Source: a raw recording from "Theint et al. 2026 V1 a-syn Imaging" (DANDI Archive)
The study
The authors inject primary visual cortex (V1) of Thy1-jRGECO1a mice with alpha-synuclein pre-formed fibrils, which seed aggregates like those of Lewy body dementias, or with a control solution, and image the awake mice through a cranial window over the following months, to ask how this pathology affects spontaneous and visually evoked neuronal activity.

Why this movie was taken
It is one of many recordings in that collection, not chosen for its content. Mouse 595, awake and head-fixed, faces a black screen 1 month after injection; no gratings are shown. The file does not say whether it received fibrils or control. Two-photon imaging of upper-layer V1. jRGECO1a, a red calcium indicator, brightens in neurons and their processes when they fire; it does not report aggregates. Left: fluorescence, fixed contrast. Right: dF/F of the same field against each pixel's 30th percentile, black 0% to white +76%, smoothed; faint flickering grain is photon noise. Acquired at 10 Hz, 4 raw frames averaged per movie frame (0.4 s), 150 frames, 0 to 59.6 s, excerpted from a 3000-frame recording. Pixels 1.1 µm, each panel about 410 µm wide. Frames are rigidly aligned; motion in depth remains, and bleaching is uncorrected. Averaging hides single spikes and fast timing.

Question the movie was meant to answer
What spontaneous activity, if any, do the neurons in this field show, where, when and how strongly?

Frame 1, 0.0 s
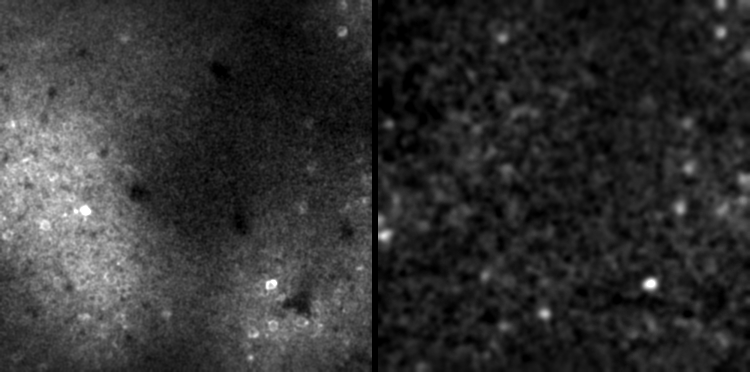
Layer 2/3 pyramidal neurons, probably most of the labelled cells here, lie in a felt of dendrites and axons in upper V1. When such a neuron fires, voltage-gated channels admit calcium, which binds jRGECO1a and brightens it; pumps and buffers then clear the calcium, with a reported half-decay of about 0.11 to 0.18 s in V1 of Thy1-jRGECO1a lines (PMC6181368), so the signal outlasts the spikes but mostly fades within one 0.4 s frame. With a black screen and no gratings, firing should come mostly from recurrent cortical input, thalamic drive and the animal's arousal or movement. The study asks whether seeded alpha-synuclein pathology alters this activity, but this mouse's treatment is unknown and aggregates are invisible here.

Several somata appear as rings because the indicator is largely kept out of the nucleus. The dark gaps are probably blood vessels, and the uneven diffuse glow mixes neuropil signal with differences in expression or optical access.

One ring-shaped neuron beside a dark gap is about 80% above its baseline, and a cell at the field's edge and a few scattered somata are more weakly raised. The diffuse neuropil signal is also raised, by roughly 8 to 16% in different parts of the field, through shared input, arousal or a small depth movement. The brightest filled soma in the glowing region shows little dF/F, so its brightness is steady fluorescence, perhaps indicator build-up or sustained calcium, rather than a transient now. One frame cannot show whether the raised cells are rising or decaying.

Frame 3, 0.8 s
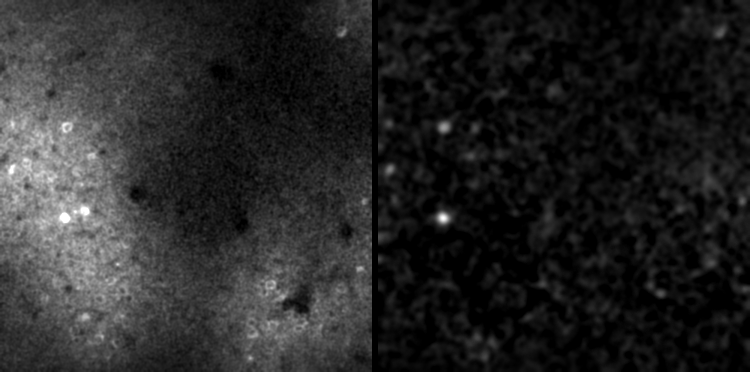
Activity has passed from one set of neurons to another, as expected when layer 2/3 cells fire in brief, separate bouts. The ring-shaped neuron beside the dark gap was on its way down: its jRGECO1a signal drops to about a third within 0.4 s and to under a fifth by 0.8 s, consistent with calcium being cleared after a short burst. The cell near the field's edge fades more gradually, and another on the same side, the strongest in the field at 0.4 s, is raised only then.

By 0.8 s, a filled soma beside the steadily bright one has risen sharply, and a ring-shaped neuron in the same glowing region rises with it. Both were quiet at 0.4 s, so they probably began firing within the last few hundred milliseconds. Shared input could explain the coincidence, but one pairing cannot establish it.

The diffuse neuropil signal, raised by 8 to 16% at 0.0 s, falls most of the way to baseline everywhere by 0.8 s, so a broad event may have been ending as the clip began. A shared fall in input or arousal could produce this, and so could a small depth shift; the two new bursts are too compact to come from it.

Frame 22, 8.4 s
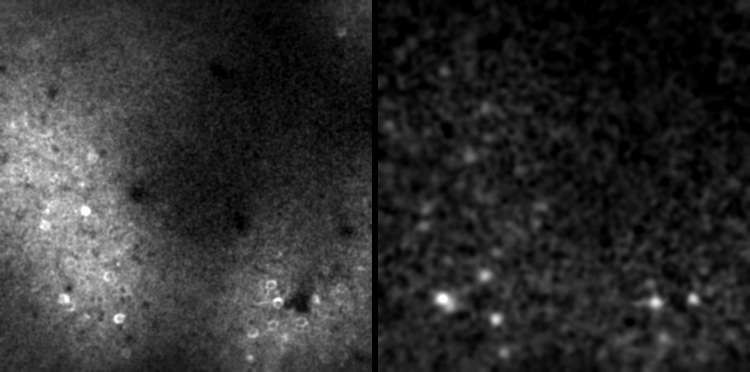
Spontaneous firing moves through changing groups of neurons, pauses, then returns with a strong joint burst in two neighbours beside the dark gap. The filled soma beside the steadily bright one stays near its peak from 0.8 to 2.4 s and drops only by 2.8 s, so it kept firing for well over a second. Other neurons follow: a cell below the gap and one low in the larger glowing region at 2.8 s, several cells around the gap at 4.8 s, and a neuron at the field's edge beyond the gap, the strongest cell at 5.6 to 6.0 s. One ring-shaped neuron is raised from 4.8 to 6.0 s, peaking at 5.2 s, through either longer firing or repeated bursts.

After a lull at 6.8 to 7.2 s, the ring-shaped neuron that was active at 0.0 s and the gap neuron just below it leap together at 7.6 s and are still very strong at 8.0 s, when a cell across the gap and others in the larger region join. By 8.4 s the upper of the pair has fallen to a quarter, while the lower stays high and at least five somata in the two brighter regions are active; the brightest was also raised at 3.2 s. A thin process leading to the lower gap neuron brightens from 8.0 s, probably its dendrite.

The neuropil rises by about 10% around these cells and nearly as much elsewhere, so shared recurrent input or an arousal change could be recruiting them, although depth motion may contribute to this diffuse part.

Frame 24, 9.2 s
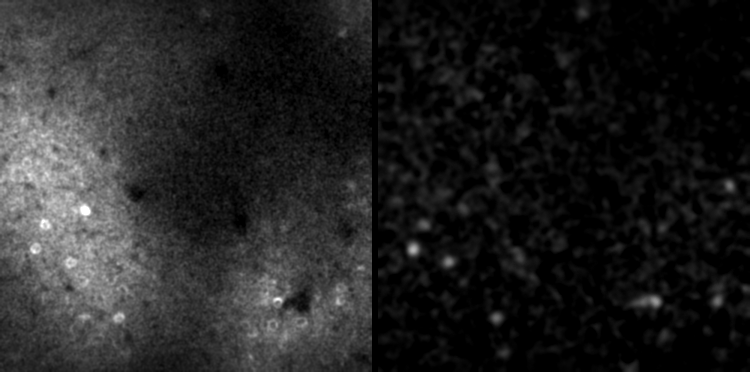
The shared episode breaks up within 0.8 s, and activity passes to other neurons while a few of the original cells stay raised. The brightest soma falls to about a third by 8.8 s and is near baseline by 9.2 s, and the cell on the far side of the dark gap is all but gone by 8.8 s. A lower soma in the larger glowing region fades more slowly. The neuron beside the gap loses little by 8.8 s and is still raised at 9.2 s along with its attached process, so it is probably firing longer or again, with calcium also raised in what is probably its dendrite.

Meanwhile a ring-shaped neuron in the larger glowing region begins to rise at 8.8 s and is clear at 9.2 s, joined by a neighbour. The neuropil falls back, so the shared drive was probably short. The quick losses need no special explanation: in V1 of Thy1-jRGECO1a lines the indicator's half-decay was 0.11 to 0.18 s (PMC6181368), so most of a burst's signal should go within 0.4 s, and it is the slow fades that point to continued firing. A small depth shift may still add to the weaker changes.

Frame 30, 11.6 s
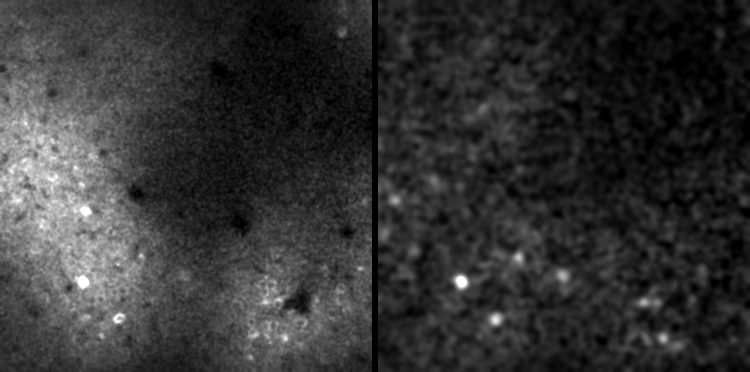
The network passes through a brief lull, then several neurons fire together again, about 3 s after the 8.4 s episode. First, the ring-shaped neuron and its neighbour that were active at 9.2 s drop out by 9.6 s. The cell next to them, only faintly raised at 9.2 s, strengthens through 10.0 s and is near baseline by 10.4 s, a short bout of its own.

The neuron beside the gap and its attached process brighten again at 10.8 to 11.2 s, having faded in between, so this cell fires in repeated bouts. By 11.6 s, a soma low in the larger glowing region leaps from a modest signal to at least 60% above baseline, probably a burst of spikes, and the ring-shaped soma below it rises to a similar level in the same 0.4 s. Several smaller spots rise too. Two near neighbours starting together could share input.

The neuropil lifts broadly from 11.2 s, consistent with shared input or arousal. However, at 11.6 s the gap neuron's body dims while its process stays raised, and fine texture changes, so a depth shift may contribute to the weaker and diffuse changes.

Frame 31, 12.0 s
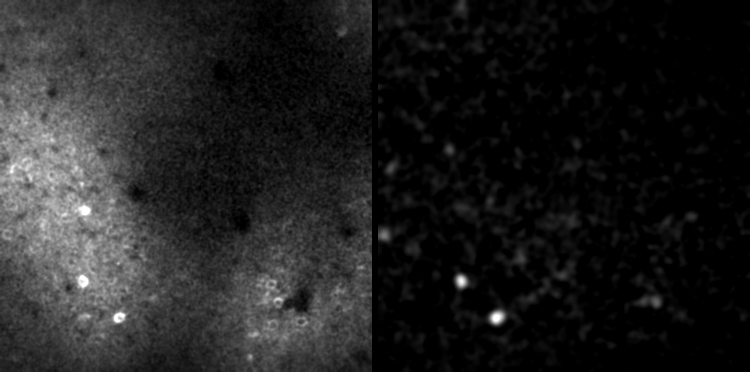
The joint episode narrows within 0.4 s to two neurons low in the larger glowing region, and both are still active. The soma that leapt up at 11.6 s is little changed once the fall in the surrounding signal is allowed for; with a half-decay reported at 0.11 to 0.18 s in V1 of Thy1-jRGECO1a lines (PMC6181368), it would have lost most of its signal had it stopped, so it is probably still spiking. The soma below it, which rose with it, keeps climbing to about 85% and is now the stronger of the two, suggesting faster or longer firing. Shared input could have recruited both, with each cell's own spiking setting its time course.

The smaller spots raised at 11.6 s mostly fade, and only a weak trace remains beside the gap. The neuropil drops across nearly the whole field, even where few cells are visible, while rings around the gap sharpen again. So broad and fast a fall may reflect a slight movement of tissue back in depth, which weakens the earlier case for shared input or arousal, although a shared fall in background input is not excluded. The two strong somata are the firmest evidence of firing here.

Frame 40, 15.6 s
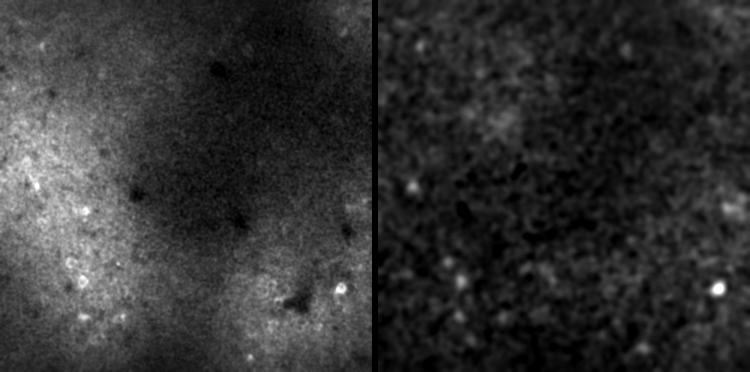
Firing passes from the two strong neurons to smaller, scattered bouts, then to one neuron on the far side of the dark gap. Both strong somata are still high at 12.4 s, when the upper ring-shaped cell beside the gap adds a single burst of its own; they fade by 12.8 s and have little signal left at 13.2 s, consistent with calcium clearance after more than a second of firing. A cell at the inner border of the larger glowing region is raised from 12.8 s and fades by 13.6 s, and by 14.4 s only weak spots remain.

The neuron across the gap, weakly raised at 12.8 s, returns at 15.2 s and leaps at 15.6 s to about twice its baseline, probably adding a burst of spikes before earlier calcium clears. A ring-shaped cell in the larger region also peaks at 15.2 s and is already falling.

The neuropil lifts broadly at 15.6 s, but the steadily bright soma dims and the soma that burst at 11.6 s reappears as a weak ring. A depth shift probably explains much of this lift, but not the far stronger local leap.

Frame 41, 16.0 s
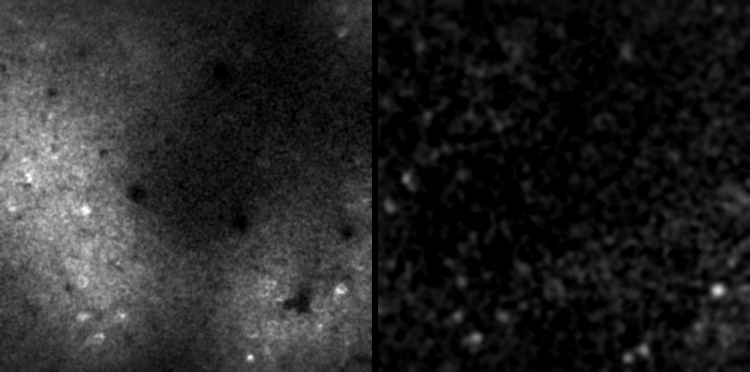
The neuron across the dark gap has probably stopped its burst or slowed its firing. Its jRGECO1a signal falls within 0.4 s but is still the strongest in the field, as expected while pumps clear the remaining calcium. No other cell takes over with a comparable rise. A soma low in the larger glowing region and a small spot near the lower edge below the gap rise only modestly, so any new firing there is weak.

The neuropil drops across almost the whole field, including the dark middle where few cells are visible, while the steadily bright soma recovers and the ring that reappeared at 15.6 s dims. This reversal supports the earlier reading that the 15.6 s lift was mostly tissue moving in depth, not a network-wide event. The same movement could reveal the faint new spots and exaggerate the neuron's decline, so its earlier leap remains the best evidence of firing in this episode.

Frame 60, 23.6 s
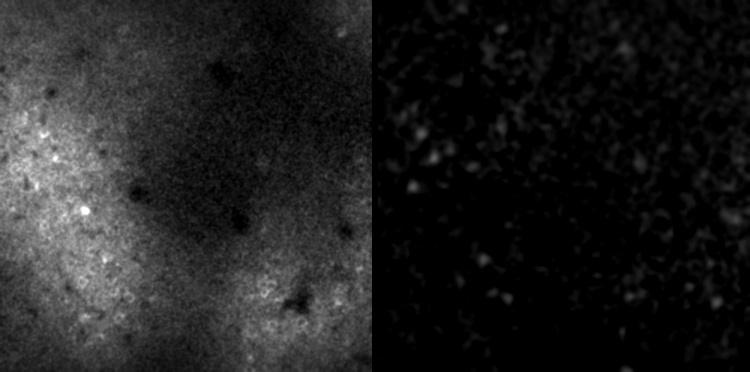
The network almost falls silent, then one gap-side neuron fires hard before several others join in both brighter regions. The neuron across the dark gap loses its signal by 17.2 s, and almost nothing rises above baseline at 18.4 s. The steadily bright soma also dims then, so a depth shift probably deepens this apparent silence.

The neuron beside the gap breaks the silence at 18.8 s, becomes the strongest cell in the field at about twice its baseline by 19.6 s, and is still clearly raised at 20.0 s; a signal that builds for most of a second implies a sustained spike train. A cell to its lower edge, out in the larger region's direction, fires with it at 18.8 to 19.2 s. At 20.0 s the cell across the gap has fired again and scattered cells far above both regions rise. By 21.2 s two somata dominate the larger region: one near the field's edge had begun at 20.0 s, while the other was quiet then. Both fade by 22.0 to 22.4 s, while the cell across the gap peaks at 21.6 s and a lower soma, weakly raised at 20.0 s, climbs again to a maximum at 22.0 s. Such staggered recruitment suggests a loosely shared drive or spread through recurrent connections, though chance overlap is possible.

The neuropil remains lifted at 22.4 s, then falls below baseline by 23.2 s; background input or depth motion could explain this. Only weak spots remain.

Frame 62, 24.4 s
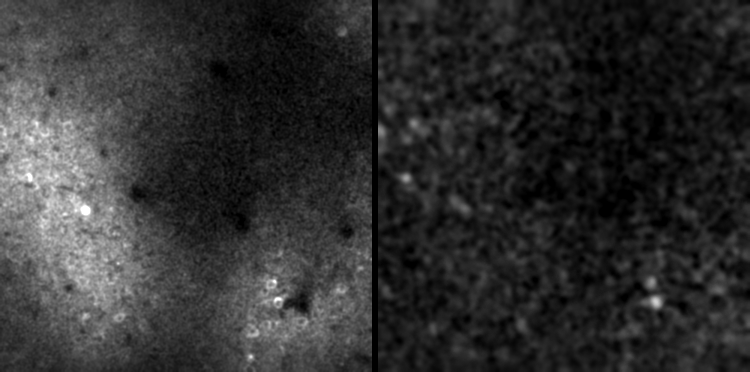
The network's weak activity gives way to a sharp burst in the neuron beside the dark gap, followed by firing in its neighbour. The gap neuron is near baseline at 23.6 s and leaps to the strongest signal in the field by 24.0 s, with its ring standing out clearly, so it probably fired several spikes within those few hundred milliseconds. By 24.4 s it is slightly dimmer but still raised, as expected when firing slows while pumps clear the calcium.

The ring-shaped cell just above it becomes clear only at 24.4 s; a faint spot near it at 24.0 s probably belongs to another cell. Such short-range recruitment could reflect a recurrent connection or shared input. A soma above the larger glowing region is raised only at 24.0 s.

The neuropil lifts across most of the field at 24.4 s while many rings in the larger region blur, so depth movement probably explains much of that lift and could strengthen the neighbour's rise.

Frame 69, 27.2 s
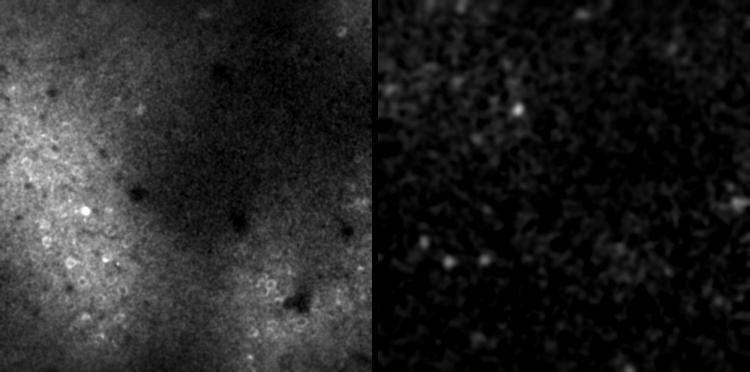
The ring-shaped cell above the gap neuron turns its modest rise at 24.4 s into a large burst, so that earlier rise was probably the start of real firing. By 24.8 s it is nearly twice its baseline, among the strongest signals so far, while the gap neuron has lost its clear rise. It stays very high at 25.2 s, then drops to about a quarter by 25.6 s. That pace fits ordinary calcium clearance once spiking stops, because the half-decay reported in V1 of Thy1-jRGECO1a lines is 0.11 to 0.18 s (PMC6181368). The cell fires again, at about half that strength, at 26.8 s; the gap neuron is moderately raised at 25.6 s and weakly to 26.8 s, so the two neighbours alternate rather than fire as one.

In the larger region, one soma stays raised from 25.2 to 26.4 s, peaking at 26.0 s, whereas a lower one rises at 24.8 s and again at 26.8 s. By 27.2 s, firing has passed to three other cells there and one above the region. The neuropil has dropped, favouring sparse, staggered firing over network synchrony, though different rings coming into view mean depth motion may contribute to the switch.

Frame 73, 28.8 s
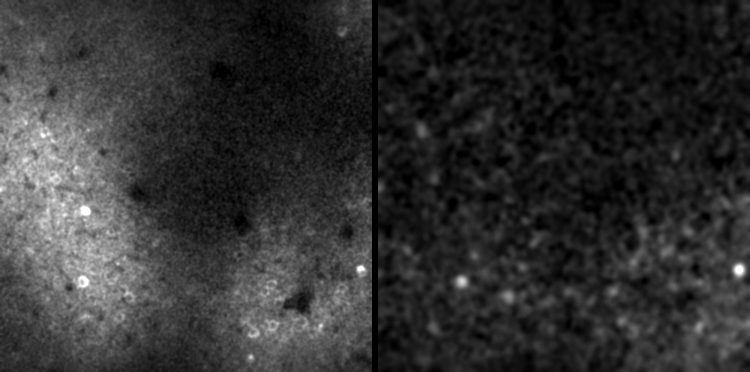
The network fires in two brief waves separated by a near-lull, and the second uses different neurons from the first. At 27.6 s, a neuron on the far side of the dark gap leaps from near baseline to the strongest signal and loses it by 28.0 s. Another toward the field's edge rises with it but fades more slowly. A ring-shaped neuron in the larger region, already active at 27.2 s, strengthens and stays raised through 28.0 s, so it probably fires longer or repeatedly.

At 28.4 s only one cell, near the corner of the field beyond the gap, is moderately raised, and it is quiet again 0.4 s later. Then two somata leap by 28.8 s: one at the edge beyond the gap, and a ring just below the earlier ring-shaped neuron. Their large, local rises probably reflect spike bursts, and their distance favours shared input over local spread, though chance remains possible.

The neuropil lifts mainly around the gap and toward the edge. Local input could contribute, but rings appearing and vanishing suggest depth movement too.

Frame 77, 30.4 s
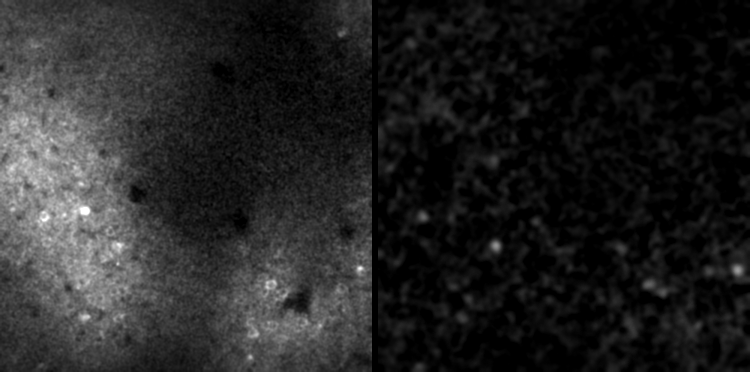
The network fires weakly in scattered cells, then two neurons, one beside the dark gap and one in the sparse middle, burst in the same moment. The edge cell from 28.8 s fades over about 0.8 s, slowly enough to suggest some continued firing, while the large-region ring drops faster. By 29.6 s several cells around the gap are modestly raised, with a faint soma in the dark middle active from 29.2 s.

At 30.0 s the upper ring-shaped cell beside the gap leaps to the field's strongest signal, and a compact soma just below the small vessel-like gap in the sparse middle rises almost as much. The second signal is as large as a cell body and has its own bright body in the fluorescence, so it is most likely a separate neuron. A faint thin line between the two could be a dendrite of either. It is not the process seen earlier, which runs from the lower neighbouring cell and does not brighten here. Both neurons fall to between a quarter and a third by 30.4 s, a pace that calcium clearance can explain.

Meanwhile a soma in the larger region, raised at 30.0 s, holds its level, a ring near the steadily bright soma joins weakly, and the edge cell rises again. The neuropil falls and nearby rings change a little, so depth movement may affect the weakest of these.

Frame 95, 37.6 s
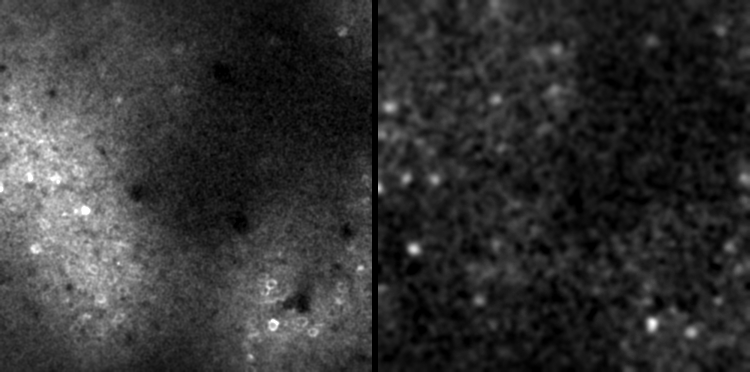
The network keeps passing strong bursts from one neuron to the next, nearly falls silent, then raises several neurons at once. At 31.2 s a cell below the dark gap nearly doubles its signal, with a neighbour to its outer side already active from 30.8 s. A ring-shaped neuron low in the larger glowing region bursts at 31.6 s, one cell of an adjoining pair across the gap at 32.0 s, and another low soma at 32.4 s. At 33.2 s three separate neurons in and above the larger region fire together. Activity then thins, and by 35.2 s the second cell of the pair across the gap and one near the upper edge stand out against an otherwise almost silent field; the soma in the sparse middle fires again at 35.6 s.

At 36.4 s several cells in both bright regions rise moderately. By 37.6 s a neuron below the gap, already raised then and quieter at 37.2 s, is the strongest, so it fired again. A cell on the outer side of the larger region almost matches it, and several somata higher in that region join.

The neuropil rises broadly at 37.6 s. Shared recurrent input or arousal could drive both, but rings lower in the larger region blur or disappear, so depth movement may inflate this diffuse lift and the weaker spots.

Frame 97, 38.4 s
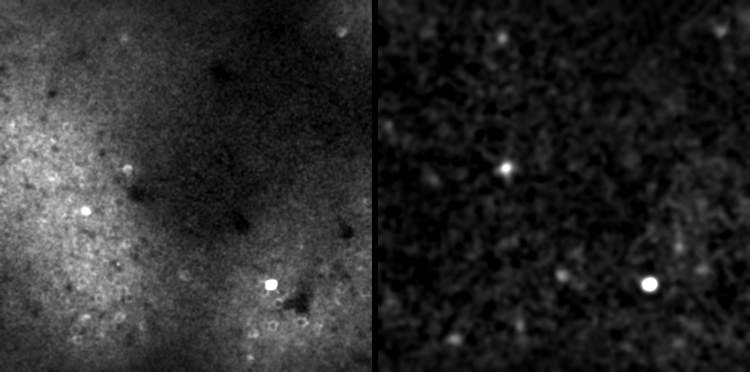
The shared rise collapses into large bursts in a few neurons. The upper of two adjoining ring-shaped cells beside the dark gap, with no comparable rise at 37.6 s, leaps by 38.0 s and is stronger still at 38.4 s, at about twice its baseline, when its ring looks filled. It is probably firing a sustained spike train, because calcium is still building rather than clearing. Its ring-shaped partner shows no separate rise.

The strong neurons of 37.6 s, below the gap and on the outer side of the larger region, lose their clear signals by 38.0 s. A soma higher in that region strengthens at 38.0 s, then fades to a trace. By 38.4 s a cell at that region's inner border leaps from near baseline, with a short extension that may be a dendrite.

The neuropil falls over the bright regions but stays raised in the sparse middle, so this is not one uniform movement of the tissue. The quick losses fit calcium clearance alone, given the 0.11 to 0.18 s half-decay reported in V1 of Thy1-jRGECO1a lines (PMC6181368), although a small depth shift may have made the earlier rise look broader. The growing gap-side signal is the firmest evidence of firing.

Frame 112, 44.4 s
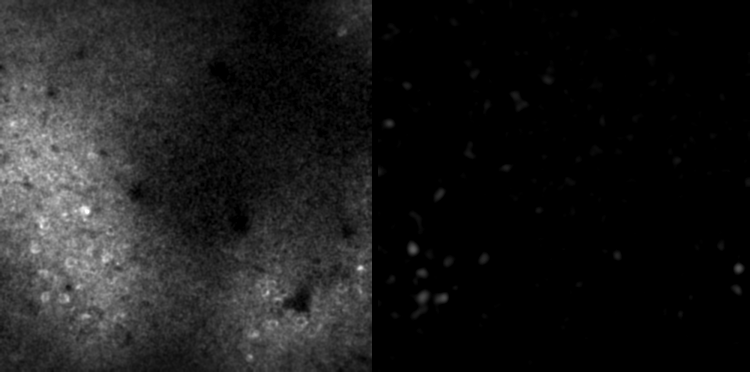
The network keeps passing strong, brief bouts between small sets of neurons until the whole field dims. The upper gap-side neuron falls to a moderate signal by 39.2 s with its ring visible again, consistent with calcium clearance once its burst slowed. A soma in the larger region, which leapt at 38.8 s beside it, stays high to 39.6 s, and a lower one rises at 39.2 s and again at 40.4 s. Adjoining cells below the gap brighten at 40.4 s; one of them more than doubles its signal at 41.2 s, and others in that cluster follow at 42.0 to 42.4 s, so close neighbours may share input.

A cell at the larger region's outer edge bursts at 41.6 s. Three widely separated neurons are strong together at 43.2 s, through shared drive or chance. By 44.0 s two of them are quiet, but the third, low in the larger region, is still raised and at least two other somata near it are stronger, so firing has gathered there.

By 44.4 s those signals have shrunk to weak rings and the neuropil is 7 to 9% below baseline everywhere, including the sparse middle. The weak rings are the same cells that fired just before, so they are probably calcium still clearing. So even a drop, with fine texture little changed, could be a shared fall in background input or a slight depth shift; the frames do not decide.

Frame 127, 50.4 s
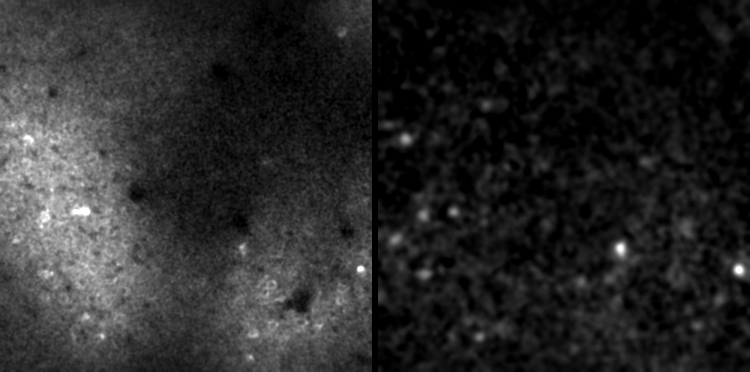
The network stays nearly silent for about 3 s, then fires in a run of separate bursts. At 45.6 s an inner-border cell in the larger region and a neuron beyond the dark gap rise weakly. By 46.4 s jRGECO1a falls 12 to 17% below baseline everywhere, including sparse tissue. The steadily bright soma dims from 45.2 to 46.4 s beyond its surroundings, which points to depth movement, though lower background input could add to it. The neuropil is back near baseline by 46.8 s, first over the larger region.

Firing resumes at 47.6 s in two ring-shaped cells around the gap and one low in the larger region. By 48.0 s the lower of those gap-side cells doubles its signal, with a neighbour joining. An outer-edge soma follows at 48.0 to 48.4 s, and another outer-side soma and the edge cell beyond the gap at 48.8 to 49.2 s.

By 50.4 s the neuron in the sparse middle, just below a small vessel-like gap, and the edge cell leap together, both from modest signals at 50.0 s and both probably firing several spikes. Their distance favours shared drive or chance over local spread. A small body touching the steadily bright soma brightens modestly; it is not the filled soma active at 0.8 to 2.4 s, which stays quiet. The compact signals far exceed the slight neuropil lift, so movement alone is an unlikely explanation.

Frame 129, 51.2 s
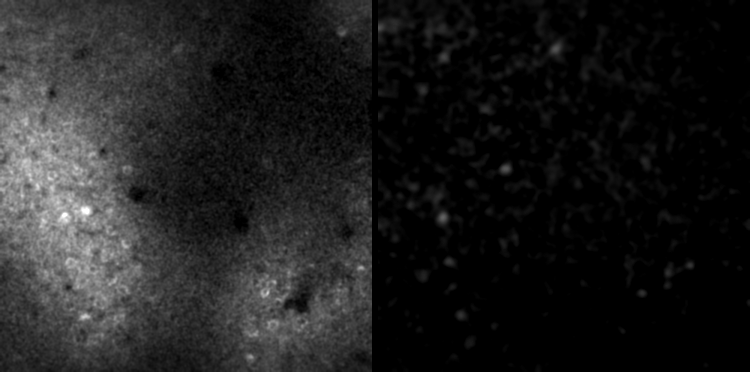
The two neurons that burst together at 50.4 s both stop or slow, and no comparably strong firing replaces them. The sparse-middle neuron drops to about a third by 50.8 s and baseline by 51.2 s, while the edge cell is still moderate at 50.8 s and loses its clear rise by 51.2 s. Different spike numbers or train lengths could explain the mismatch; the edge cell's slower fade suggests it fired a little longer, since in V1 of Thy1-jRGECO1a lines the indicator's half-decay was 0.11 to 0.18 s (PMC6181368).

In the larger region, the small body touching the steadily bright soma has faded by 51.2 s. Two lower somata, weakly raised at 50.4 s, strengthen at 50.8 s, so they probably fired later or longer, then fade by 51.2 s. Only modest signals remain, including the filled soma on the outer side of the steadily bright one, the cell that fired at 0.8 to 2.4 s, and a ring at the inner border.

The neuropil falls in two steps, most deeply around the gap. Lower background input or depth movement could deepen this lull, so the new weak signals need confirmation.

